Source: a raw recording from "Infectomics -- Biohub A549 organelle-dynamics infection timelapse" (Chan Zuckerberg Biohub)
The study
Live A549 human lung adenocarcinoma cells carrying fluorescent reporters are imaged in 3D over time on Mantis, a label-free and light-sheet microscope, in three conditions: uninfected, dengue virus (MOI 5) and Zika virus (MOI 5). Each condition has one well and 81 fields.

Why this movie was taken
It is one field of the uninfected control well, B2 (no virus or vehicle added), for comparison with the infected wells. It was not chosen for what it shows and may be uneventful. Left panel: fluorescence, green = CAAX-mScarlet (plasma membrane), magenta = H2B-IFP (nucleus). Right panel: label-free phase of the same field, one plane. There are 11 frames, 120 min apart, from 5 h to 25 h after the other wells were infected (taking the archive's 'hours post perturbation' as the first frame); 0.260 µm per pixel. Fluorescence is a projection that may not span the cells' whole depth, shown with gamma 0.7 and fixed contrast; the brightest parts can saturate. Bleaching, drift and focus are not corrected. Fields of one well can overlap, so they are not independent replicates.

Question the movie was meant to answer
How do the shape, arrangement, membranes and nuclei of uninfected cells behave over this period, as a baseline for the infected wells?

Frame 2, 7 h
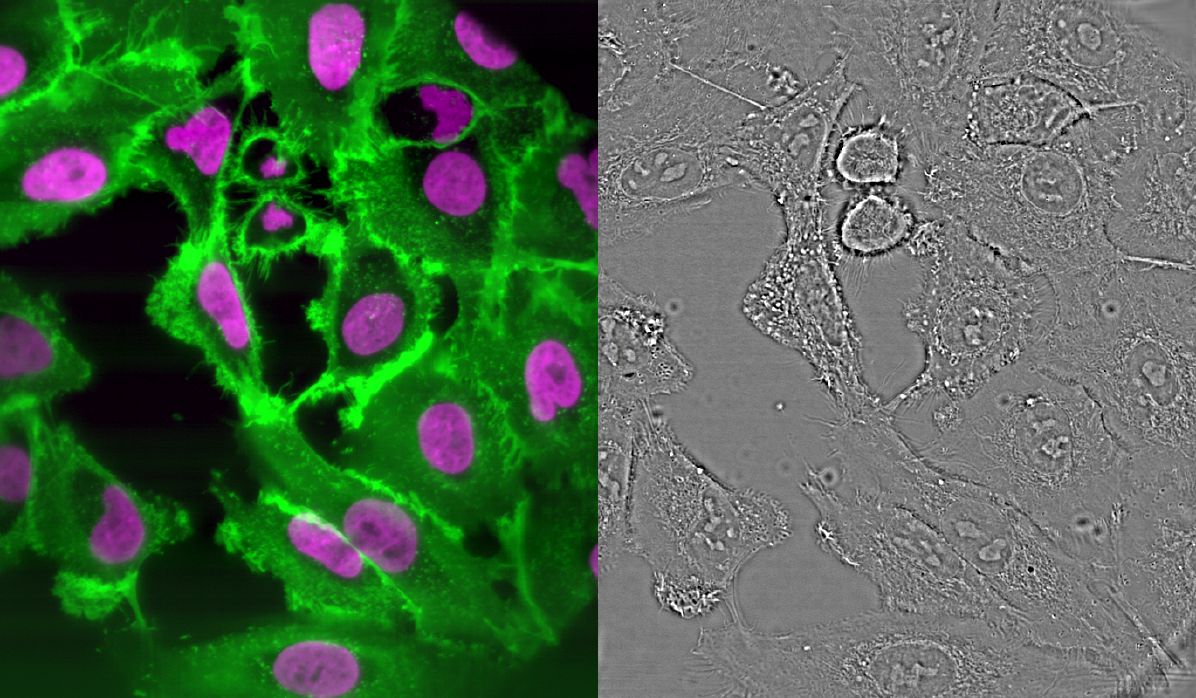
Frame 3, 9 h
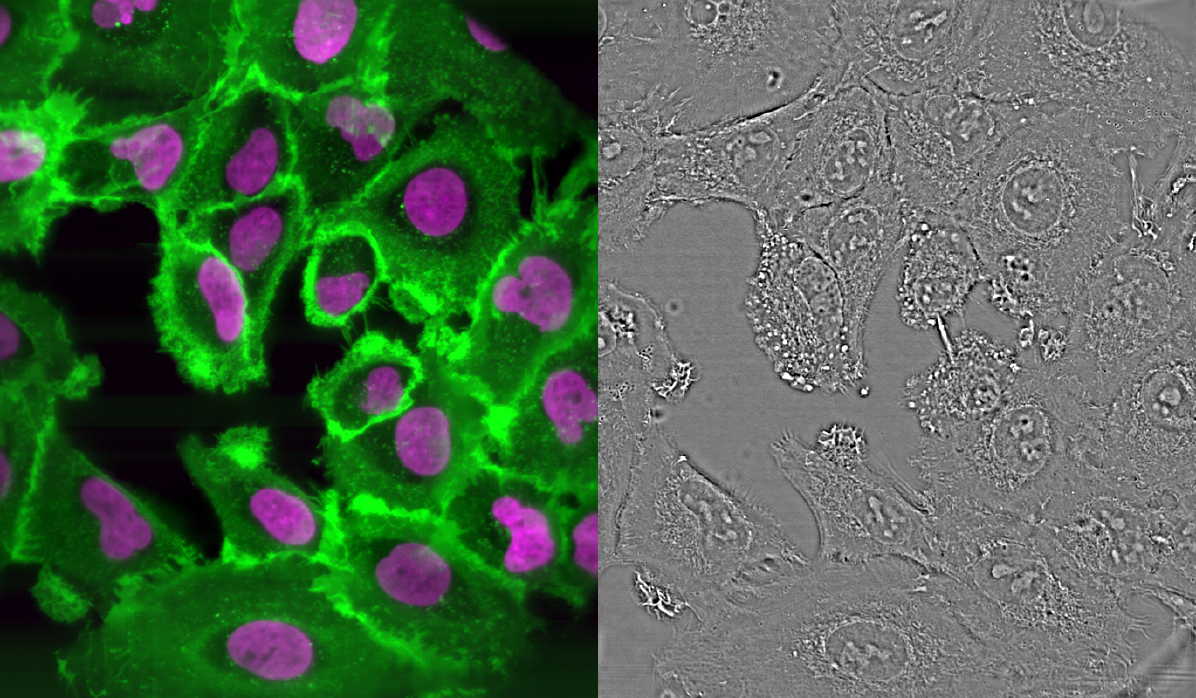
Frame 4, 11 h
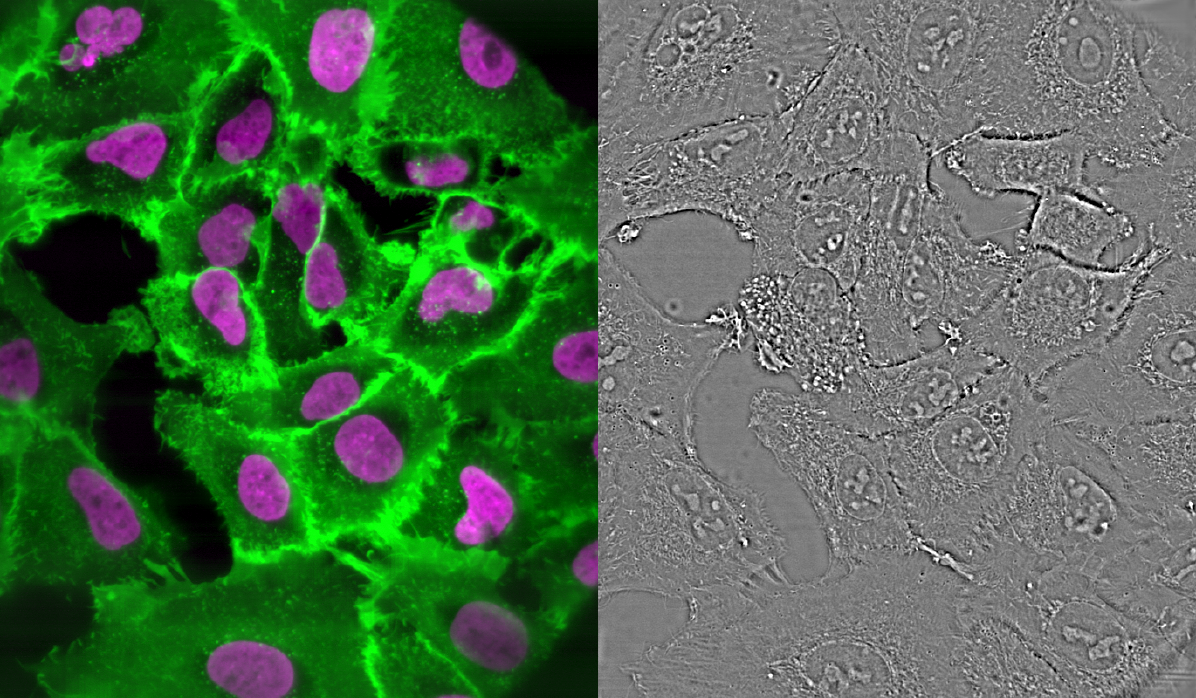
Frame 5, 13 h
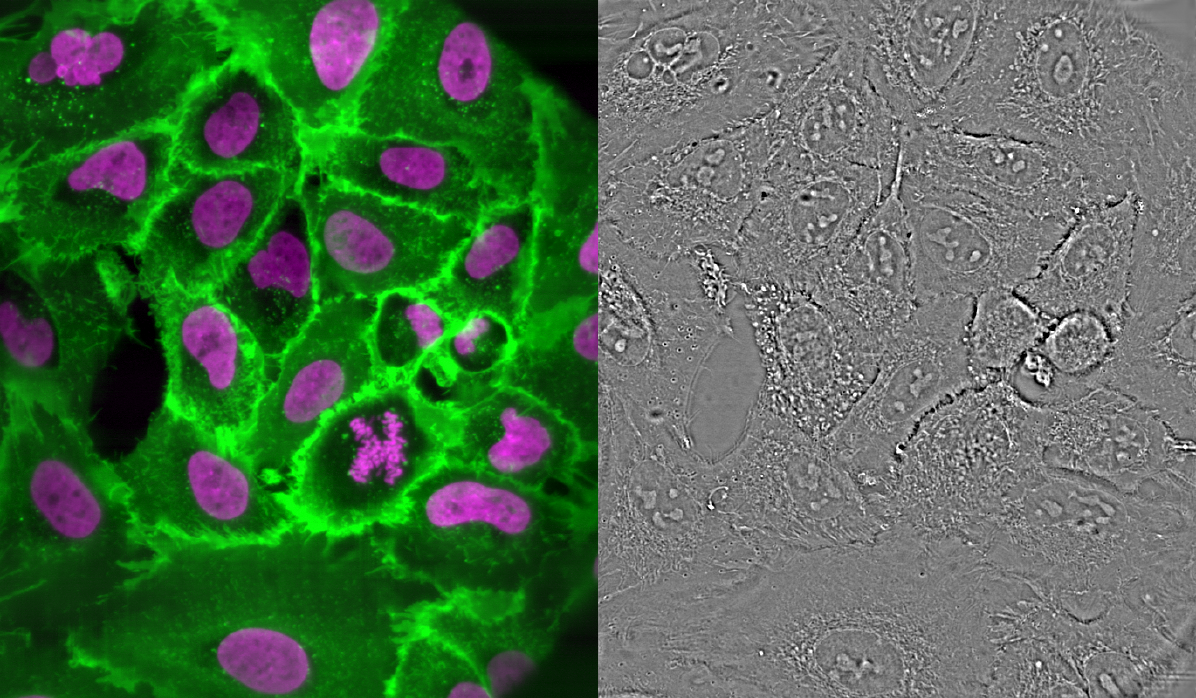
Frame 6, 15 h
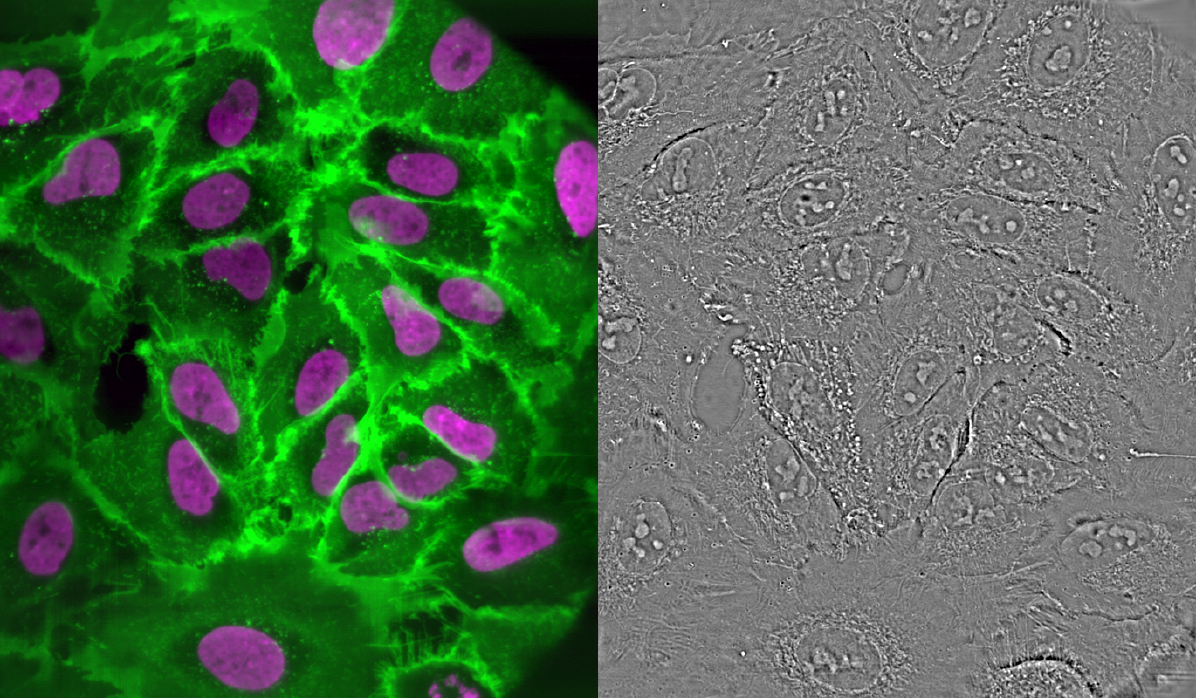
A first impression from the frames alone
One dim cell with a notched nucleus may cross most of the sheet in a persistent direction while its neighbours mostly shuffle locally. Seen: a notched or crescent nucleus with weak H2B and weak CAAX lies progressively further left in successive frames, from the round gap (7 h), through the crowded central cells (11-13 h), to the left border (21-23 h). It keeps this direction after the sheet closes, when membrane partly overlies its nucleus (19-21 h). The notes treat these as separate local events. Inference: this is one persistently migrating cell, probably crawling beneath or between neighbours, with a nucleus deformed by confinement. The weak signal could be low reporter expression or a position partly outside the projected depth. The link from 11 to 13 h is the weakest, because two adjacent nuclei could have exchanged places.

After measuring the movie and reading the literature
One dim cell crosses a closing cell sheet
In an uninfected lung-cancer cell sheet, one weakly labelled cell with a notched nucleus travelled about 100-130 µm in nearly one direction over 16-20 hours; its lead over other cells comes mostly from the hours when gaps were open, and after the sheet closed several other cells moved as far.

Two tests the full claim needs could not be run: depth order, because only a projection is given, and identity at finer than 2 h sampling. A third went against it: after the sheet closes, this cell's displacement is only fifth of 89 tracks.

What remains is real. At 5 h a poorly labelled cell sits at the upper right beside a round hole that phase shows to be empty; at 7 h that cell fills the hole, with a fibre trailing back. A lobed nucleus in low-CAAX cytoplasm then moves left at every step until it meets the border at 25 h.

The risky link is 11 to 13 h, beside a newly divided neighbour. Automatic tracking exchanged the two. Nuclear lobe, nucleoli and dim territory favour the original reading; patch correlation agrees but is weak, its phase version being right in only two of three controls. I put single identity at about 88%.

After drift subtraction the cell travels 127 µm in 20 h, or 97 µm from 7 to 23 h, and 102 µm relative to its nearest neighbours. From 9 to 23 h it covers 77 µm, first of 74 tracks, against a median of 20 µm in its own movie. The lead comes mostly from the early hours: median speed 11.7 µm/h while gaps are open and 5.1 afterwards, against 3.4 and 2.3 for other cells of the movie. Direction persists after closure (straightness 0.98), but another cell matches it, 54 µm at straightness 1.00 in field_B_2_003000. A looser linker lowers the late ranks further (15/99), and only the mover was corrected by hand, so the ranks flatter it.

Could the data format have produced it? Projection and gamma cannot create a 100 µm path, and drift is excluded; 2 h sampling could have joined two cells. Projection can create apparent overlap and part of the dimming.

The crawling-beneath idea is not supported. Strong membrane signal lies over this nucleus in 2 of 9 frames, against 36 of 157 measurements for others, and the nucleus is lobed already in the open hole. Low expression fits the dim membrane; dimness does not predict speed over 118 tracks.

A549 cells are known to differ widely in motility, with mean persistence near 78 min (PMC6841739). This is one vivid example from that tail; its cause is untested. No paper accompanies the record.

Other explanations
1. Two cells stitched at f4-f5. For: 2 h sampling, adjacent nuclei, the linker preferred the swap, phase controls only 2 of 3 and H2B patches nearly tied. Against: lobe, nucleoli, low CAAX, f5 sister H2B. About 10%.

2. Drift or sheet flow. For: nuclei shift left by a summed median of about 58 px over f2-11. Against: 102 µm relative to nearest neighbours over f2-10. About 2%.

3. Crawling beneath neighbours with confinement deforming the nucleus. For: membrane over part of the nucleus at f3 and f8; lobed nucleus; falling H2B. Against: the disc over the nucleus has >10% strong CAAX in 2 of 9 frames, against 36 of 157 measurements on other nuclei, so overlap is no commoner than usual; own dim territory at f5-f8; nuclear rim in the same phase plane as neighbours'; already lobed in the hole at f2. A projection cannot order depth: not testable here. About 8%.

4. Dim because outside the projected depth. For: threefold H2B fall over f3-10. Against: low CAAX over its territory from f1; left-edge dimming explains part. Unresolved.

5. Equal persistence in most cells. Against: median f3-10 displacement 20 µm in this movie. For, in part: several other cells equal it after closure. Refuted for most cells, not for a minority.

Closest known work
Nearest: PMC6841739 (passages read): 212 A549 cells tracked for 24 h; motility is heterogeneous between cells and over time, non-Gaussian, persistence time about 78 min. Same: cell line, duration, cell-to-cell differences. Differs: low magnification phase, no reporters, non-dividing cells only; the passages read do not follow one cell through a closing sheet. Left as new: only this individual example with membrane and nuclear labels.
PMC7075903 (passages read): persistent uncoordinated motility in confluent corneal epithelial sheets; theory and velocity correlations, not one long-range cell.
PMC9604284 (passages read): NMuMG colonies on fibres, single-cell straightness and speed (7.9-17 µm/h) in mixtures of TGF-β1-treated and untreated cells; induced subpopulations, not a spontaneous mover.
PMC6039982 (opened): A549 single-cell tracking for toxin response; no match for speed, motility, migration or displacement.
PMC5155609 (abstract only): model of a single softer cell in a nearly confluent layer; elastic mismatch and motility, not tested here.

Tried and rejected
Automatic linking swapped the nuclei at f4-f5 and gave the f2 nucleus no parent; both links were set by hand. Only the mover was hand-curated, which biases ranks in its favour. Claim of exceptional movement after closure: rejected (rank 5/89). Membrane overlap as a sign of crawling beneath: rejected (2/9 against 36/157). Dimness as predictor of speed: none. Of the f6-10 competitors, other5 (66 µm) looks like a link error and one other2 track (48 µm) has unstable H2B; other4 (54 µm) looks sound. H2B loss as biology: not separable from depth and edge falloff. Searches for crawling beneath neighbours or rare persistent movers: no direct match.

